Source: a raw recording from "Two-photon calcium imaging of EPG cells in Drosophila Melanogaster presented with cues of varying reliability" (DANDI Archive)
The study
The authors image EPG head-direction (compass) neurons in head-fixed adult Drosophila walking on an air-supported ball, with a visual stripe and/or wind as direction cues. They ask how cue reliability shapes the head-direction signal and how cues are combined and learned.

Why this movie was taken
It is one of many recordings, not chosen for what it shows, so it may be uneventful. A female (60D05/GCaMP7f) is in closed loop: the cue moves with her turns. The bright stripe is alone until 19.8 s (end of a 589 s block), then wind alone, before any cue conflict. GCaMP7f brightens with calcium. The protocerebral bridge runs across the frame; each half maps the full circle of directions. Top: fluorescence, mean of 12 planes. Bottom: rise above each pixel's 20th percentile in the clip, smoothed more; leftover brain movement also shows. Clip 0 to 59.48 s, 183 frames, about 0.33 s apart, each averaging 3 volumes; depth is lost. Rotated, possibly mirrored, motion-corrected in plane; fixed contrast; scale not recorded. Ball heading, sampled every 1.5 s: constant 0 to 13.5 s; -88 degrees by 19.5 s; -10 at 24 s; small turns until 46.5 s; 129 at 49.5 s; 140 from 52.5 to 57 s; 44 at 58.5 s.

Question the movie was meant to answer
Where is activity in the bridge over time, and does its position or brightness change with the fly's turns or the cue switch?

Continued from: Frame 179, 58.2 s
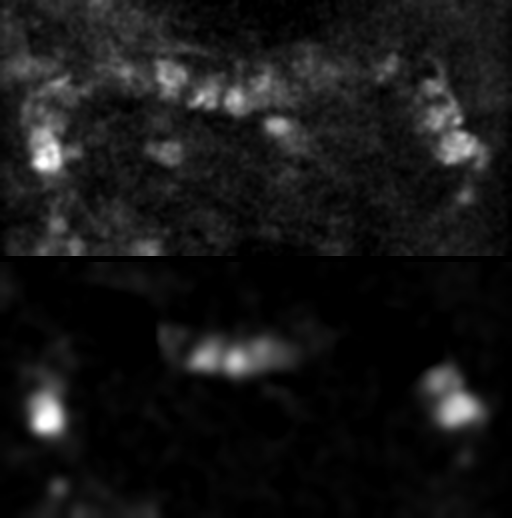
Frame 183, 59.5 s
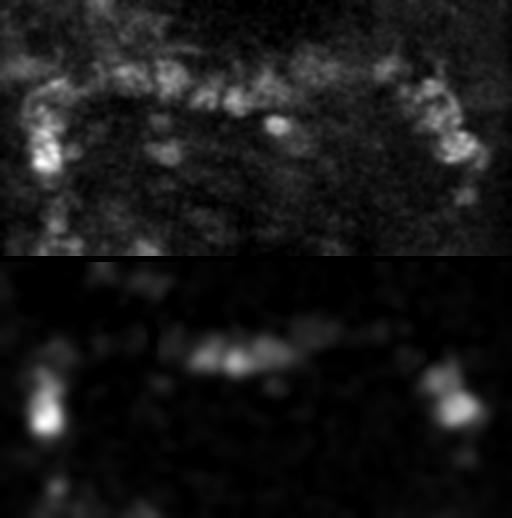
The compass keeps most of its regained drive but moves its bump by less than one glomerulus. By 58.8 s it leans back: GCaMP7f rises in the lateral member of the first half's trio and in the second half's inner glomerulus, while the first half's far lateral glomerulus dims. By 59.5 s this reverses. The far lateral glomerulus recovers, its inward neighbour partly lights up, and weak activity appears at the second half's medial end. These paired changes support wrapping in the first half; for the second copy the evidence is one faint frame.

The ball's turn from 140 to 44 degrees should move the bump about two glomeruli onward, judging from the turn near 24 s. The final lean has the right direction but is too small, so a short lag now looks less likely than I suggested at 58.2 s. Because the bump tracked the turns near 24 and 34 s, also with wind alone, the missing stripe is not a sufficient explanation. PEN drive may be weak at this moment, wind input may be pinning the bump, or she may have turned back after the last ball sample.

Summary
EPG neurons represent heading as one bump on the ellipsoid-body ring, copied into each half of the bridge. In other work, recurrent excitation sustains it, inhibition sharpens it, PEN neurons shift it with turns and ring neurons tie it to cues.

With the stripe on and ball heading constant, the bump held its place from 0 to 13.7 s, apart from a brief wobble at 1.0 s, while its peak weakened. It moved about half a glomerulus by 15.0 s, then swung back and forth by about one glomerulus at a time (16.3 to 18.3 s) and settled one and a half glomeruli from its start by 19.6 s, GCaMP7f rising ahead and falling behind in both halves. Matched shifts fit one ring bump, probably driven by turns through PEN neurons.

The bump survived the switch to wind at 19.8 s, swung with a turn by 24.2 s, returned by 25.8 s and wavered. It then moved further medially in the first half and laterally in the second by 37.6 s, and held until 45.1 s with its edge probably wrapped round the bridge's end. It faded from about 50 s and rebrightened by 58.2 s, without following two large ball turns.

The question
Largely answered. Activity forms one patch per half that moves in matched steps (0.0, 16.7, 25.8 and 37.6 s), later split across the bridge's ends (59.5 s). Position agrees with the ball to within about 25 degrees through 24 s, the bump trailing by about one frame. From 28.5 to 46.5 s its steps still follow small turns, at about half their size (33.0 to 34.5 s is the clearest), but the offset slips: about 60 degrees by 25.8 s and more by 37.6 s. The bump then barely moves during the changes to about 140 and back to 44 degrees. Sampling every 1.5 s hides brief turns, but not a net turn this large.

Brightness falls when the ball is constant (7.5, 22 and 54.3 s) and rises with movement (15.0, 24 and 58.2 s), under either cue. The fade around the switch begins near 18.6 s, before the stripe goes off, shows no break at 19.8 s and recovers by 24.2 s, so the switch causes no visible loss. One switch cannot separate wind anchoring from drift.

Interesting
1. The link between bump and ball heading shifts under wind, by slips at 25 to 28 s and 34 to 38 s and by missed turns after 47 s. Wind may re-anchor the compass through plastic ring-neuron synapses, or the bump may drift under a weaker cue, as it does in darkness in other work (PMC12724720). The mismatch is fairly sure, its cause unsure. Full-rate heading data, repeated switches and a no-cue control would test this.

2. The midline spot rises by 16.0 s and fades from 18.6 s. It follows activity in one bridge sector slowed by about 2 s, and smaller spots do the same for other sectors, so they are probably EPG cell bodies with slow calcium. Its fade over the first seconds, before the bump moved, is less well explained. Separate planes and single-cell labelling would confirm its identity.

3. The two copies change strength unequally. The second half is weaker at 16.7 and 18.3 s, which could reflect uneven labelling of glomeruli or side-specific turn drive. Its dips at 26.5, 33.3 and 35.0 s coincide with dimming of spots away from the bridge, so they are probably brain movement. A calcium-insensitive marker would separate these.

